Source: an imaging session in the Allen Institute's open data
# VIP cells in visual cortex twice reverse their response to familiar pictures

VIP interneurons in the primary visual cortex of a trained mouse have a well-known signature. They fall quiet when a familiar picture appears, recover in the gap before the next, and surge if a picture fails to arrive. The 20 cells recorded here behaved that way for most of an hour.

Twice, for four to five minutes, the pattern turned over. The same pictures excited about half of the cells, chiefly while the mouse was moving. The surge for missing pictures disappeared, and the pupil at times opened as wide as it did in darkness. The mouse carried on with its task, and each time the usual pattern came back. The cause is unknown and could lie in the brain or in the eye. In either case, what a familiar picture on the screen did to these cells depended on conditions that changed within minutes.

## The circuit and the experiment

VIP cells are inhibitory neurons named for a peptide they make, vasoactive intestinal peptide. Other work has shown that they chiefly inhibit somatostatin (SST) interneurons, which inhibit the dendrites of excitatory cells and also inhibit VIP cells in return. Active VIP cells can therefore release excitatory cells from inhibition. They are recruited by locomotion and receive cholinergic input from the basal forebrain (see Fu and colleagues, 2015). Only VIP cells were recorded here, so every statement about their partners is inference.

The cells lay 175 µm deep, in layer 2/3, in a field of about 350 by 400 µm in a 165-day-old female mouse. They expressed the calcium indicator GCaMP6f and were imaged 31 times per second. Activity is given as the percentage change in fluorescence (ΔF/F), averaged over all cells unless stated otherwise. Errors and shaded bands are standard errors across trials.

The head-fixed mouse, free to run on a disc, watched one of eight natural pictures flash for 250 ms every 750 ms. It earned water by licking when the picture changed. Five minutes of grey screen came before and after the task, and a short film ended the session. The mouse had seen these pictures in 13 earlier sessions, but this was the first in which some flashes, 141 in all, were left out.

The mouse was impulsive and seldom ran. It began a bout of licking about every 2.9 s and so aborted 1,092 of 1,192 trials. Because a change comes only after a pause in licking, single pictures often repeated for tens of seconds. The mouse licked to 65 of 84 changes (77%), against 36% of repeats that followed a similar pause. It also licked on 8 of the 11 formal no-change trials, so its discrimination was at best modest.

## In the usual mode, every cell climbs through the gaps

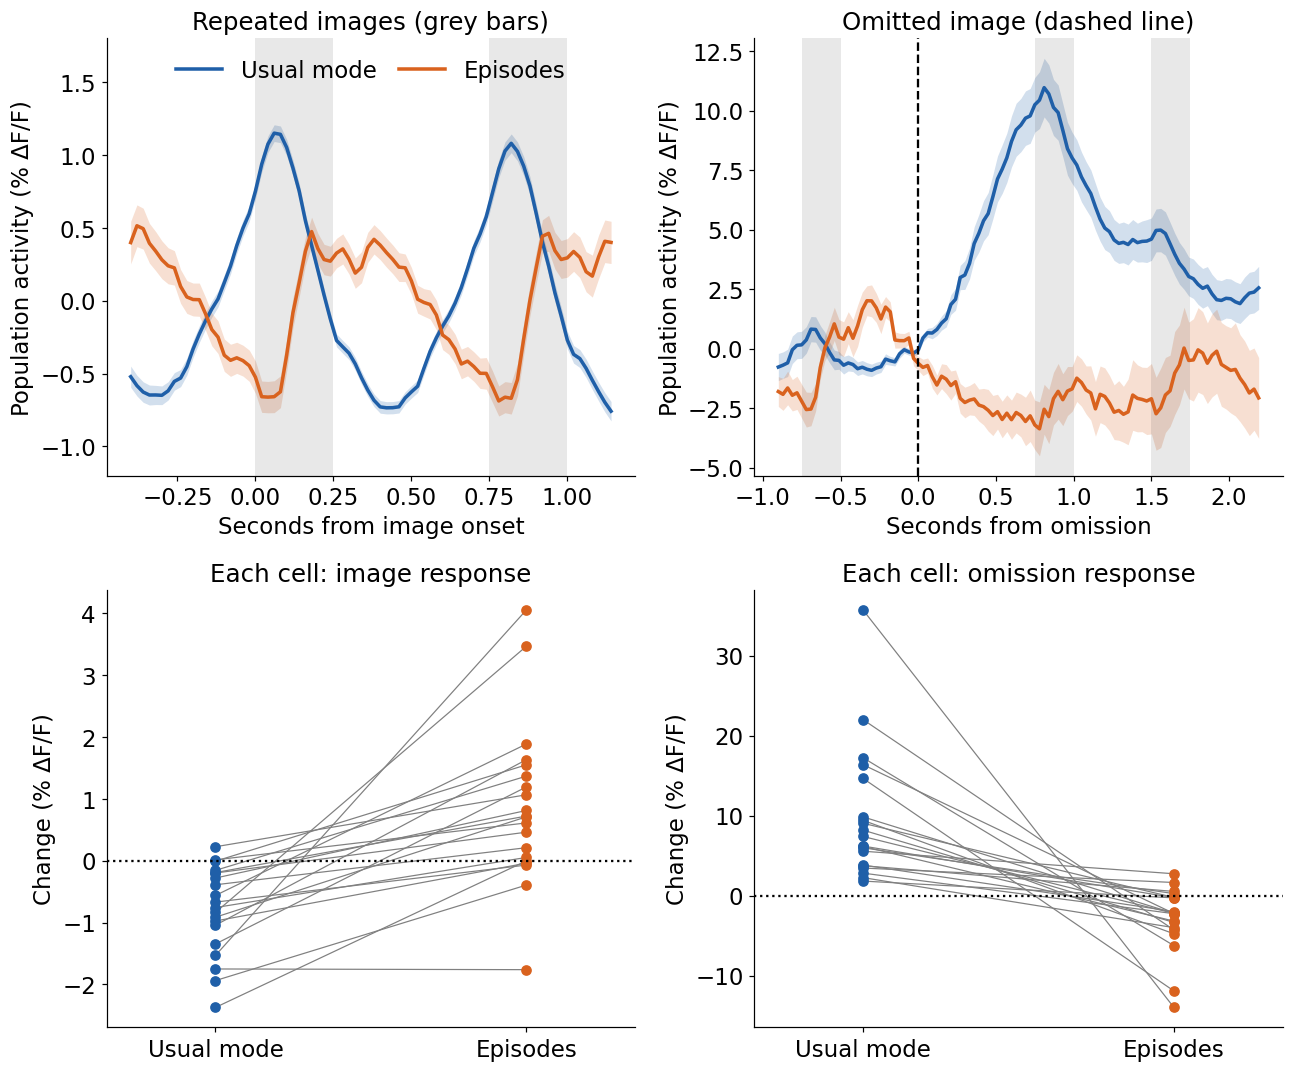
The blue traces show the pattern that held for 84% of the task; all traces are shifted to lie near zero. All 20 cells grew more active during the grey gap, by an average of 1.4% over its last 300 ms. Activity peaked about 70 ms after the picture appeared and then fell until about 410 ms. The early fall was significant in 14 cells, and no cell showed a clear rise over the same interval. No cell was indifferent to the sequence.

When a picture was omitted, the climb continued and steepened until the next picture cut it off. The population rose by 9.6 ± 1.1% across 115 omissions. Every cell responded significantly, with individual averages from 1.8% to 36%. Neither running speed nor pupil size changed measurably after an omission.

The cells needed little or no experience of omissions to do this. The mouse's very first omission produced almost nothing (0.8%), but the second and third gave 8.2% and 10.4%, and the first ten averaged 5.6%. The response was still strong at the end of the hour.

This matches earlier findings in the same task (Garrett and colleagues, 2020). Spike recordings suggest that such ramps in visual cortex are an after-effect of the preceding picture, with no separate signal for the missing one (Nitzan and Buzsáki, 2025). The probable mechanism is that each picture recruits inhibition, perhaps from SST cells, and VIP cells recover as that inhibition fades.

## For two spells of several minutes, the pattern turns over

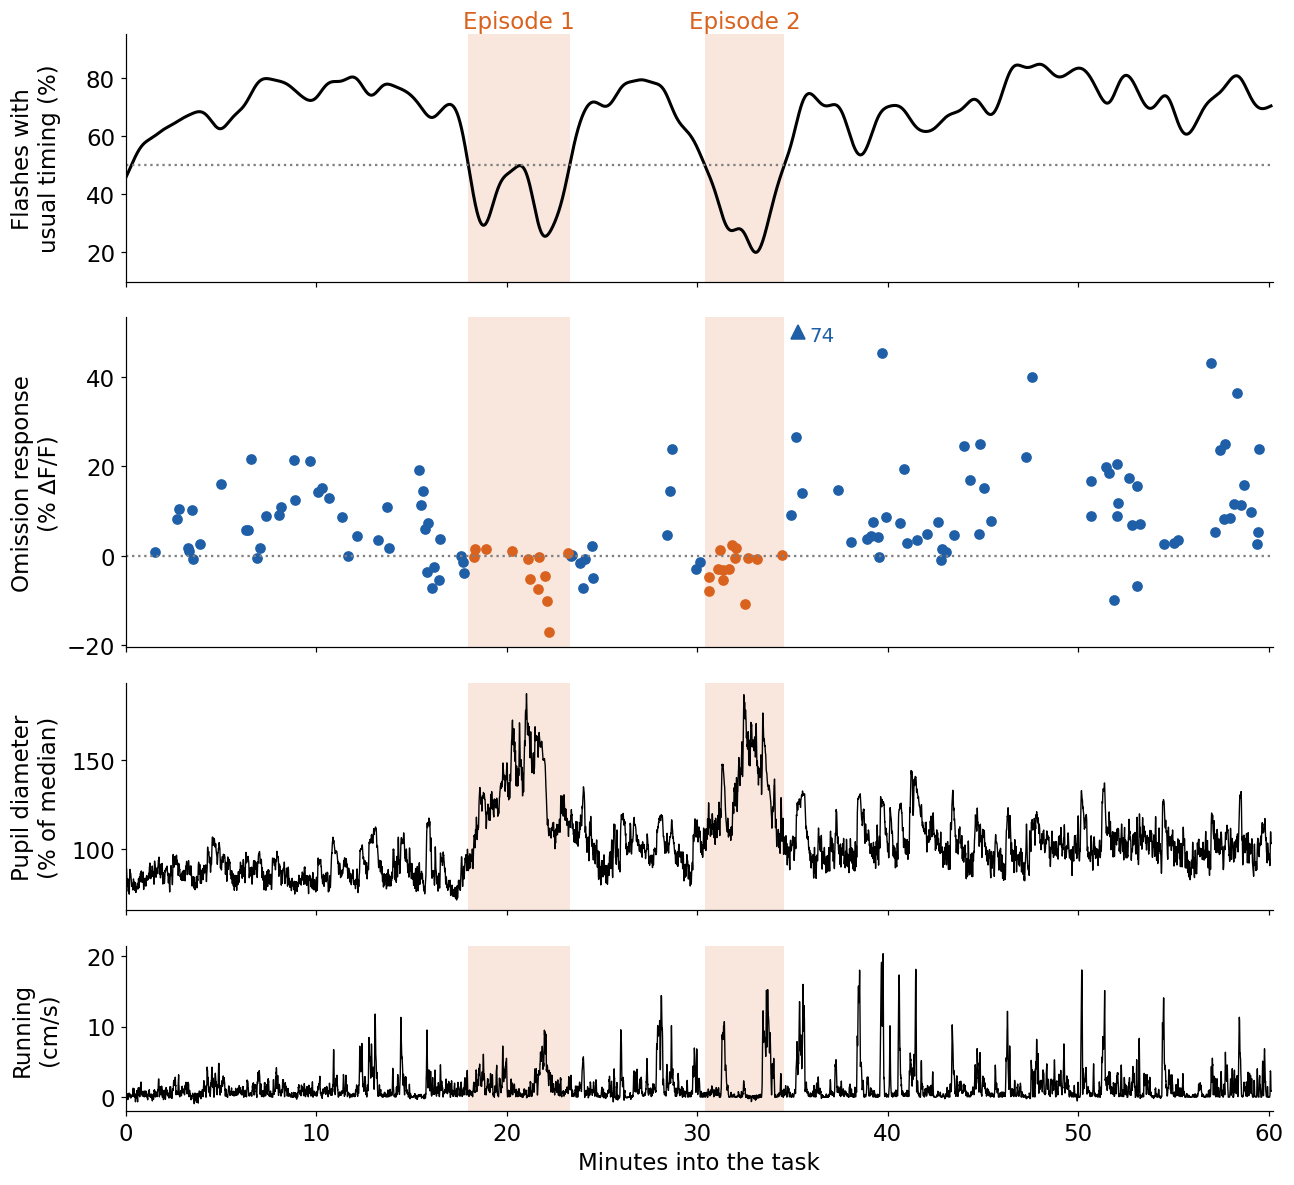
The top trace follows the share of ordinary flashes on which activity was higher at picture onset than in the gaps on either side. Apart from the opening seconds, it fell below half in just two stretches: minutes 18.0 to 23.3 and minutes 30.4 to 34.6. These are the two episodes, shown in orange in both figures.

During the episodes, activity sank through the gap and jumped after the picture appeared, reaching half its peak at about 125 ms. The response to a picture went from −0.8% to +0.9%, and was +0.8% when the episodes were located from one half of the flashes and measured on the other. Eleven cells were now significantly excited, and only one was still significantly suppressed. Much the same cells led both episodes: their response sizes in the first and second correlated at 0.78. All eight pictures suppressed the population in the usual mode, and seven gave a positive average response in the episodes. The excitation came in bursts, with three half-minutes supplying half of it.

The episodes first stood out in the omissions and the pupil, although neither set their boundaries. The 26 omissions inside them were followed by a fall of 2.9 ± 0.9%, as expected of cells that have lost an excitatory input. Not one of them produced a rise above 2.4%, whereas 67 of the other 115 produced more than 5%. The omission response was smaller in all 20 cells. Between the episodes it returned on only three of 12 omissions, all near minute 28.5, but after the second it averaged 13%.

The cells had not simply shut down. Their mean activity was about 8% in the episodes, close to the 6.8% before the first and the 8.4% after the second, though below the 13% between them. The main change was in when they were active. The mouse also kept working. It began 20 lick bouts per minute, against 19 at other times, and caught 10 of 15 changes, against 55 of 69. Those numbers are too small to exclude a moderate loss of performance.

The reversed pattern resembles the one reported for novel pictures, which drive VIP cells and leave them with little omission response (Garrett and colleagues, 2020). Here it arose with nothing new on the screen. A plausible mechanism is that each picture delivers both excitation and inhibition to VIP cells, and that the episodes weakened the inhibition enough to uncover the excitation.

## The reversal comes with a wide pupil, but ordinary arousal does not reproduce it

In both episodes the pupil's typical diameter was about 130% of its median for the task, and it peaked above 180%. For comparison, it was typically about 150% when the screen went dark at the end of the session. Running hardly differed, averaging 1.9 cm/s in the episodes and 1.1 to 1.8 cm/s in the stretches around them.

Pupil size alone did not determine what the cells did. With the pupil between 100% and 135% of its median, omissions gave +12.0% outside the episodes and −2.5% inside them. The omission response also failed about two minutes before the first episode, while the pupil was still small. Seven omissions in that interval averaged −2.4%, and seven just after the episode averaged −1.8%. Suppression by ordinary flashes was also weak at those times (−0.1% and −0.3%), so the transitions were probably gradual.

Movement enlarged whichever pattern was present. In the usual mode, a picture lowered activity by 0.8% when the mouse was still and by 1.3% when it was moving faster than 3 cm/s, in step with the higher activity there was to suppress. In the episodes, the corresponding responses were +0.2% and +2.1%. The excitation was thus barely detectable at rest, but the omission response was absent whether or not the mouse moved.

The obvious faults of recording do not explain the reversal. A trace of screen light reached the detector and marked each picture at the correct time and with much the same strength in both modes, so the display and the clocks were working. The reversal survived subtraction of the surrounding tissue's fluorescence and correction for sideways brain motion. The focal plane did drift, and 15 cells brightened or dimmed more than twofold over the session. But that drift was slow and did not reverse, and the five stable cells showed the same switch in omission response, from +6.8% to −2.8%.

Two explanations remain, and both are guesses. One is a prolonged neuromodulatory state, distinct from the brief arousal that accompanies walking, which widens the pupil and tips the balance between VIP and SST cells. The other is optical. A film over the eye, or blur from the wide pupil itself, could have lowered the contrast on the retina. VIP cells are known to be driven by low-contrast gratings and suppressed by high-contrast ones, with SST cells preferring high contrast (Millman and colleagues, 2020). The eye stayed open and the mouse still caught most changes, but neither fact excludes blur.

## The stream of pictures holds the cells down, some pictures more than others

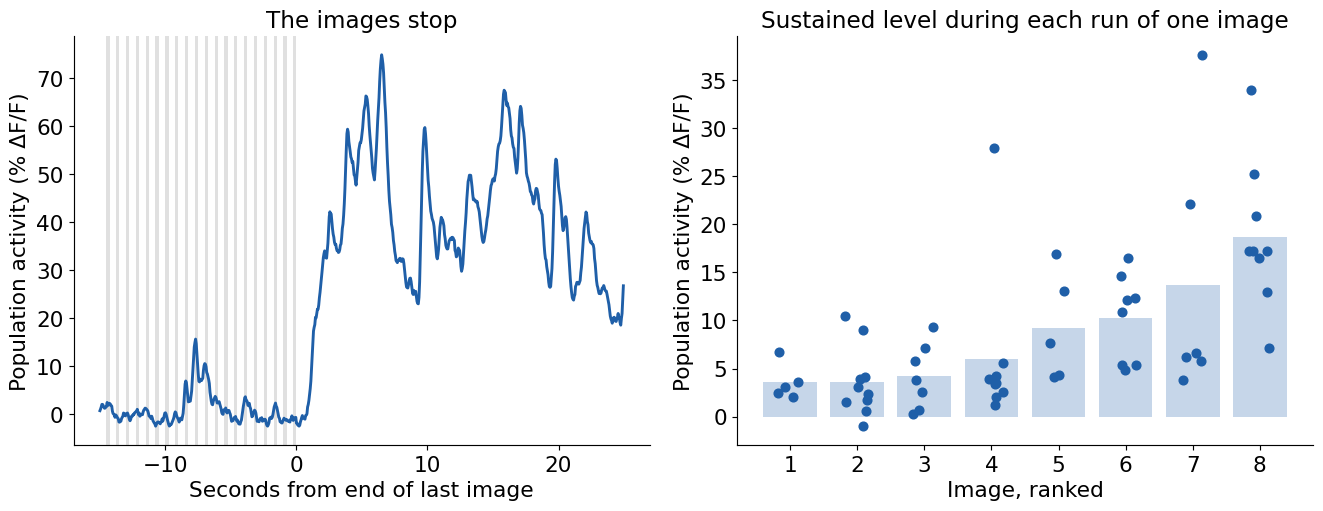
The ripple with each flash was small beside the sustained effect of the whole sequence. About a second after the last picture of the task, the population began to climb. It went from 1.4% in the final ten seconds of the task to 44% over a 20-second stretch of grey screen, with 19 of 20 cells rising. An ordinary omission may therefore reveal only the beginning of what the cells can do when pictures stop.

That was a single event, and the mouse may well have been startled by it. Longer stretches tell the same story, however. With the mouse still, activity averaged 13.9% on the final grey screen and 4.8% in the last ten minutes of the task, and it was higher on grey in all 20 cells, whether drift was brightening or dimming them. At the start of the session it dropped from 7.4% on grey to 2.4% in the first five minutes of pictures; 16 cells fell, but one supplied nearly half of the drop. Grey screen also meant no task, so engagement may have contributed.

The long runs of a single picture exposed a further effect. Each dot in the right panel is one of 59 such runs in the usual mode. Sustained activity ranged from 3.6% under the two most suppressive pictures to 18.7% under the least suppressive. That picture hardly held the cells down at all: late in the task, with the mouse still, they were as active under it (about 14%) as on grey. Eighteen of 20 cells distinguished the pictures, and 16 were most active under the same one. Picture identity accounted for 41% of the variation between runs (p < 0.001 against shuffled labels), and for 20% when predicting runs that had been left out.

This effect is less secure than the reversal. The mouse tended to move more under the less suppressive pictures, and allowing for running, pupil, licking and time cut the share to 24% (p = 0.046). The ranking also agreed only loosely between the two halves of the session (correlation 0.2 to 0.5, depending on the dividing point). In its favour, the effect was undiminished when only still periods were counted (40%, p = 0.001), and the ranking predicted sustained activity within the episodes (rank correlation 0.66 over 15 runs).

That last result suggests that the episodes reversed the timing of activity while leaving some of its dependence on the picture intact. One guess is that the cells read a pooled quantity, such as the contrast falling on this patch of cortex. Their shared favourite is weak evidence for that, because cells that fluctuate together often agree by chance, and the pictures themselves were not available to test the idea.

## A change of picture excites the cells briefly, and water does not

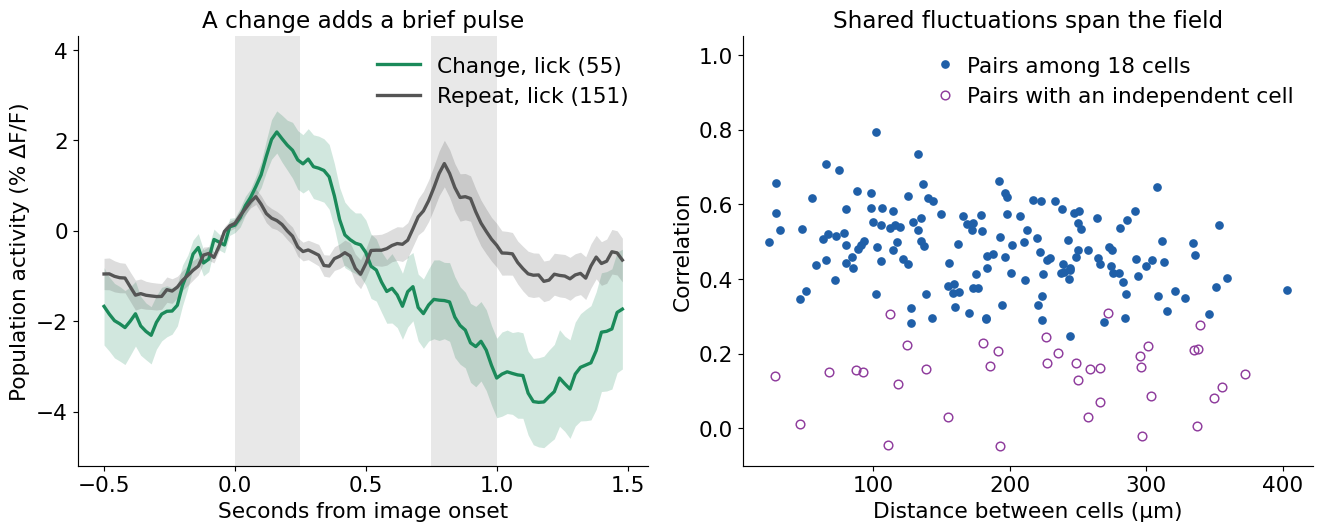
Even in the usual mode, a picture could excite these cells if it differed from the last one. A change raised activity by 1.6 ± 0.4%, peaking at about 160 ms, where a comparable repeat lowered it by 0.3%. The difference was significant in 11 cells.

The mouse's many needless licks provide a control, shown in the left panel. Changes followed by a lick gave 1.8%, while repeats followed by a lick gave no rise at all. The pulse also came before the typical lick, at about 400 ms. It may nonetheless be tied to a prompt response, because it was weak (0.5 ± 0.5%) when the mouse did not lick within 400 ms. The 14 missed changes gave 0.8 ± 0.9%, too uncertain to distinguish from the successes. The likeliest source is a fresh set of excitatory inputs that have not adapted to the repeated picture.

Water, which always followed a change, did not excite any cell significantly. In the second or so after a reward, the population lay 1.3 ± 0.9% below its level before the change. VIP cells across the cortex are activated by reward during early learning of an auditory task (Szadai and colleagues, 2022). Its absence here could reflect long training, continued suppression by the pictures, or the mouse slowing down to drink.

## During the task, eighteen cells move together and two go their own way

Over the task as a whole, the cells rose and fell largely as one. Measured in half-second steps, pairs correlated at 0.41 on average, against zero when their records were shifted in time. A single shared pattern carried 47% of the variation. As the right panel shows, similarity faded only slightly with distance, from 0.46 for cells within 100 µm to 0.35 for cells more than 250 µm apart.

Locomotion was part of the shared signal. Eighteen cells followed running speed, and population activity averaged 23% above 5 cm/s against 5.7% at rest. Yet running, pupil, licking, brain motion, changes and omissions together predicted only 23% of the population's variation in held-out stretches. With those influences removed, pairs still correlated at 0.35. Much of the common drive thus came from something else, which could include the sustained effect of the pictures, unmeasured movements, cholinergic input or coupling among VIP cells.

The two cells that ignored running, with correlations of about 0.01, were also the two least coupled to their neighbours. Pairs involving them correlated at 0.14, against 0.48 among the other 18, and the two were only weakly related to each other. Both climbed through gaps and omissions like the rest. One was the only cell that pictures still suppressed during the episodes, when its mean activity doubled. Suppression by pictures and recruitment by running may therefore arrive by separate routes. The independence of these two cells was not fixed, however. During the closing film, both joined a few large shared bursts, correlating with the rest at about 0.4, and they followed running about as closely as the others did (0.33 and 0.22).

## What this session adds

In this mouse, VIP cells formed a closely coupled group that locomotion pushed up and most familiar pictures held down. Their omission response behaved like the start of an escape from that suppression: it was there within the first few omissions, it resembled the opening of a far larger rise when the pictures stopped, and it was missing in and around both episodes.

If VIP cells disinhibit their neighbours in the accepted way, then during the episodes, at least while the mouse moved, the moment of greatest disinhibition shifted from just before each picture to just after it. An average over the hour hides that shift entirely. Two episodes in one animal cannot show how common it is, but they do show that picture-driven VIP cells are not by themselves evidence that the picture on the screen is new.

